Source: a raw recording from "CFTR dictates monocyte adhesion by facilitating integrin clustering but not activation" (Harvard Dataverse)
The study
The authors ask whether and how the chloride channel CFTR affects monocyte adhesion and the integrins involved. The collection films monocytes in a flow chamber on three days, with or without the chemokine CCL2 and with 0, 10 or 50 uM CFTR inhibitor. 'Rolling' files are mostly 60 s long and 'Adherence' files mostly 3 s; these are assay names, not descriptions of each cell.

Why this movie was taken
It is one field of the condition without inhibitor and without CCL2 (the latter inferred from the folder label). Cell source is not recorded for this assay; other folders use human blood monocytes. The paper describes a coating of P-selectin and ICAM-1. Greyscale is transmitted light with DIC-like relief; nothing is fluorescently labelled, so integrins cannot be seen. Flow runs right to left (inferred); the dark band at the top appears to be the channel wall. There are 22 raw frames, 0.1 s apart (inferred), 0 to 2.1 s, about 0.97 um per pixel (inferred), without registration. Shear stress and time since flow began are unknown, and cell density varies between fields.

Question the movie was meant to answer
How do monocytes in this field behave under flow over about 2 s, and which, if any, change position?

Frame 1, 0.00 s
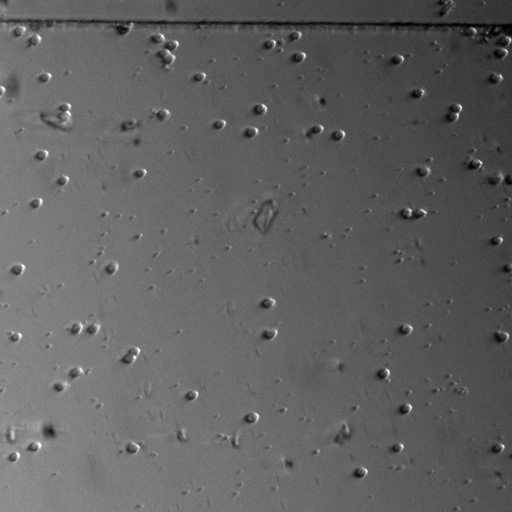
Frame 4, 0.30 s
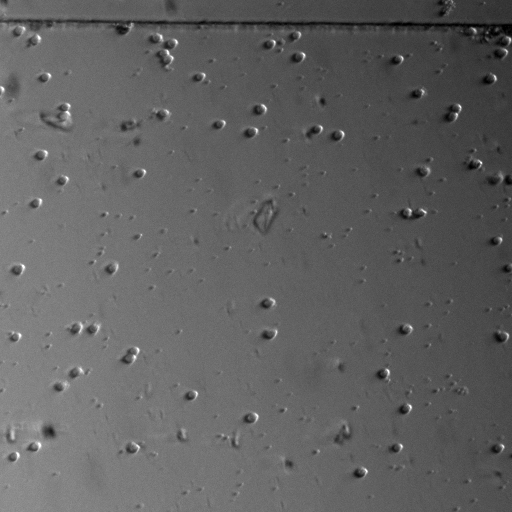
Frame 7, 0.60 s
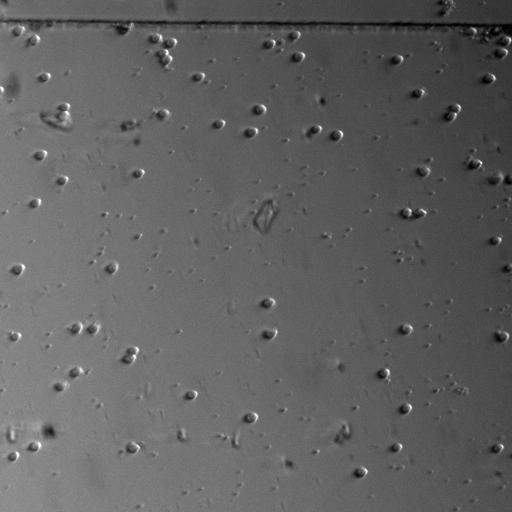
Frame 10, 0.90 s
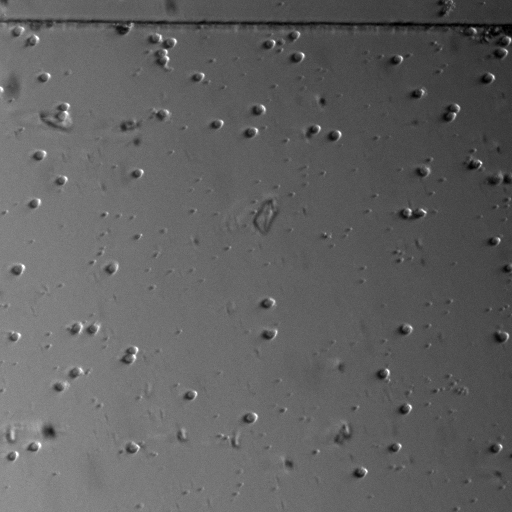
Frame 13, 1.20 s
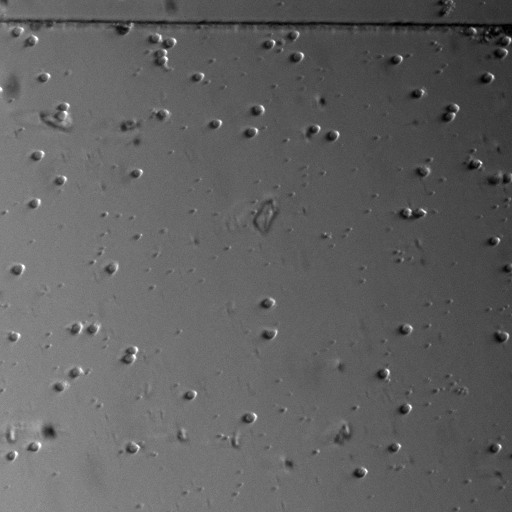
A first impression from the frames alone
Holding monocytes seem to carry or touch small bodies, while creepers look smooth. Frames: in the enlarged upstream region, the cells that stay put (the upper single with a small body on its upstream side, the clump-edged cell near the upstream edge, the textured single with small dots close by, and the irregular touching pair) have rough outlines or small bodies against them. Cells that creep there (the early jumper, the stacked pair, the two leading singles) look smooth and round, although one creeper nears fixed debris. Known: platelets bound to monocytes through P-selectin-PSGL-1 can raise integrin activity and adhesion. Inference: platelet-decorated or pre-activated monocytes could be the baseline arrested fraction without CCL2, which would confound comparison between inhibitor conditions. Chance overlap with surface debris, or debris acting as a physical stop, is equally open.

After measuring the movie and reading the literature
Stuck monocytes look rougher than creeping ones
In films of white blood cells under flow, about half of the cells that stay put (45 of 93) have an uneven outline or small bodies on them, against about one in eight of the slowly creeping cells (16 of 128), but the films cannot show whether roughness causes the sticking or follows from it.

Monocytes in this field either stay within a pixel of their place over two seconds or creep downstream. The first reader noticed that the stayers look untidy and the creepers smooth. That is there. In the named region all five holder positions scored rough or body-bearing and none of the five creepers clearly did. Over the whole field the shuffled scoring gave 10 of 21 holders and 2 of 30 creepers; over five fields, 45 of 93 and 16 of 128. Three of four other fields repeat it; the small CCL2 field does not.

The effect should not be overstated. About half of this field's holders are smooth. I had seen this movie's motion before scoring, and a shape measure that ignores my scores and cell contrast gives a smaller difference: not significant in this movie alone (AUC 0.63), present when pooled (AUC 0.66, p=0.0006). Among creepers, the rough ones moved farther. The scored result survives stratifying by position and counting every excluded object against it. Single raw frames were used, without averaging, and blur of the size the creepers' motion would cause barely changes the measured difference.

What goes with holding is mainly the outline of the cell. Rough cells without a touching body were 22 of 72 holders and 4 of 92 creepers; smooth cells with a touching body, 8 of 72 and 4 of 92, which is not significant. Bodies just beyond the cell are no commoner at holders. Lanes that creepers later covered held as many bodies as neighbouring lanes (6 against 6.2), and some creepers pass fixed bodies without stopping, so debris is not a general brake.

Field 6 is the same place filmed a few seconds earlier. The nine rough or body-bearing holders shown, counting the touching pair as one, look the same there, so these features did not arise in this movie, and the two fields are not independent samples. The pair slid about 2 pixels between recordings.

Cause and order are untested. No rough cell was seen arriving, and nothing identifies a platelet; spread platelets could look like roughness, so they remain possible at about one in five. My preferred reading, at about even odds, is a different cell state or type, including shape change after arrest. The nearest paper opened, PMC6572270, found that separating platelets lowers leukocyte adhesion under flow; what is new here is the cell-by-cell count. The source paper could not be opened, and its record is silent. Labels for platelets and viability, with filming from arrival, would decide it.

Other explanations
1. Platelets on monocytes promote arrest (first reader). For: touching bodies of any kind 20/72 holders vs 5/92 creepers (odds ratio 8.9, p=2e-5); one or two creepers appear to carry a body. Against: without a rough outline the body effect is not significant (8/72 vs 4/92). That test is weak, and platelets spread on a cell could themselves look rough, so it does not exclude them. Nothing identifies a platelet. About 20%.

2. Roughness is a consequence of arrest (flattening, collecting particles); 3. another cell type or dying cells. Neither can be separated here; both lie inside the 50% of the best explanation.

4. Debris as a physical stop. Against: the lanes creepers later covered held 6 bodies vs 6.2 expected over 22 lanes; about four creepers are seen passing glass-fixed bodies. Lanes already crossed held 2 vs 3.75 expected, too few to interpret. About 5%.

5. Chance overlap with surface debris: may supply part of the touching category. About 10%.

6. Imaging or scoring artefact. Motion blur: measured creeper steps are 0.19 px per frame (median), 0.77 px (5th percentile of signed steps). Blurring the holders by 0.25 or 0.8 px leaves pooled AUC 0.70 and 0.69; 2.4 px, well beyond most steps, reduces it to 0.63; a harsher kernel equivalent to about 3 px removes it (0.56, p=0.18). Scorer bias is not fully excluded, because the score-free measure gives a smaller effect. About 15%.

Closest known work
PMC6572270 (opened, passages) is the nearest: whole blood over TNF-stimulated arterial endothelium; platelet-leukocyte aggregates adhere, and EDTA treatment to separate platelets lowers leukocyte adhesion. Same: a flow-chamber link between bound platelets and adhesion. Differs: labelled cells, endothelium, patients; the passages read make no cell-by-cell comparison of rolling and holding. What is left as new: the count of rough holders vs rough creepers in unlabelled monocytes on P-selectin/ICAM-1, and the persistence of the rough holders between two recordings.

PMC13685610 (opened, passages): follow-up on actin cortex and integrin clustering, with kit-enriched monocytes; the passages do not mention platelets or texture of held cells.

PMC4557830 (abstract only): arsenic, monocyte adhesion and platelet-monocyte interactions. PMC3656870 (abstract only): THP-1 arrest through tethers on VCAM-1. PMC11658764 (abstract only): neutrophil changes after arrest under flow.

Lead from memory, not tested: papers on platelet-monocyte complexes and secondary tethering; not found by search.

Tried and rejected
Template correlation as roundness: no separation. Off-cell bodies around holders, creepers and random points: no holder excess at 8-13 px, weak excess at 13-20 px. Left/right position of bodies: the same 2:1 ratio in both groups, probably relief shading, discarded. First lane test (1 of 25 with bodies) was biased because cells hide bodies; replaced. Field 6 was not pooled (same place). The 'holding' pair slid about 2 px between recordings, so it is very slow rather than fixed. The first blur test used a kernel far wider than the motion; repeated with measured widths.

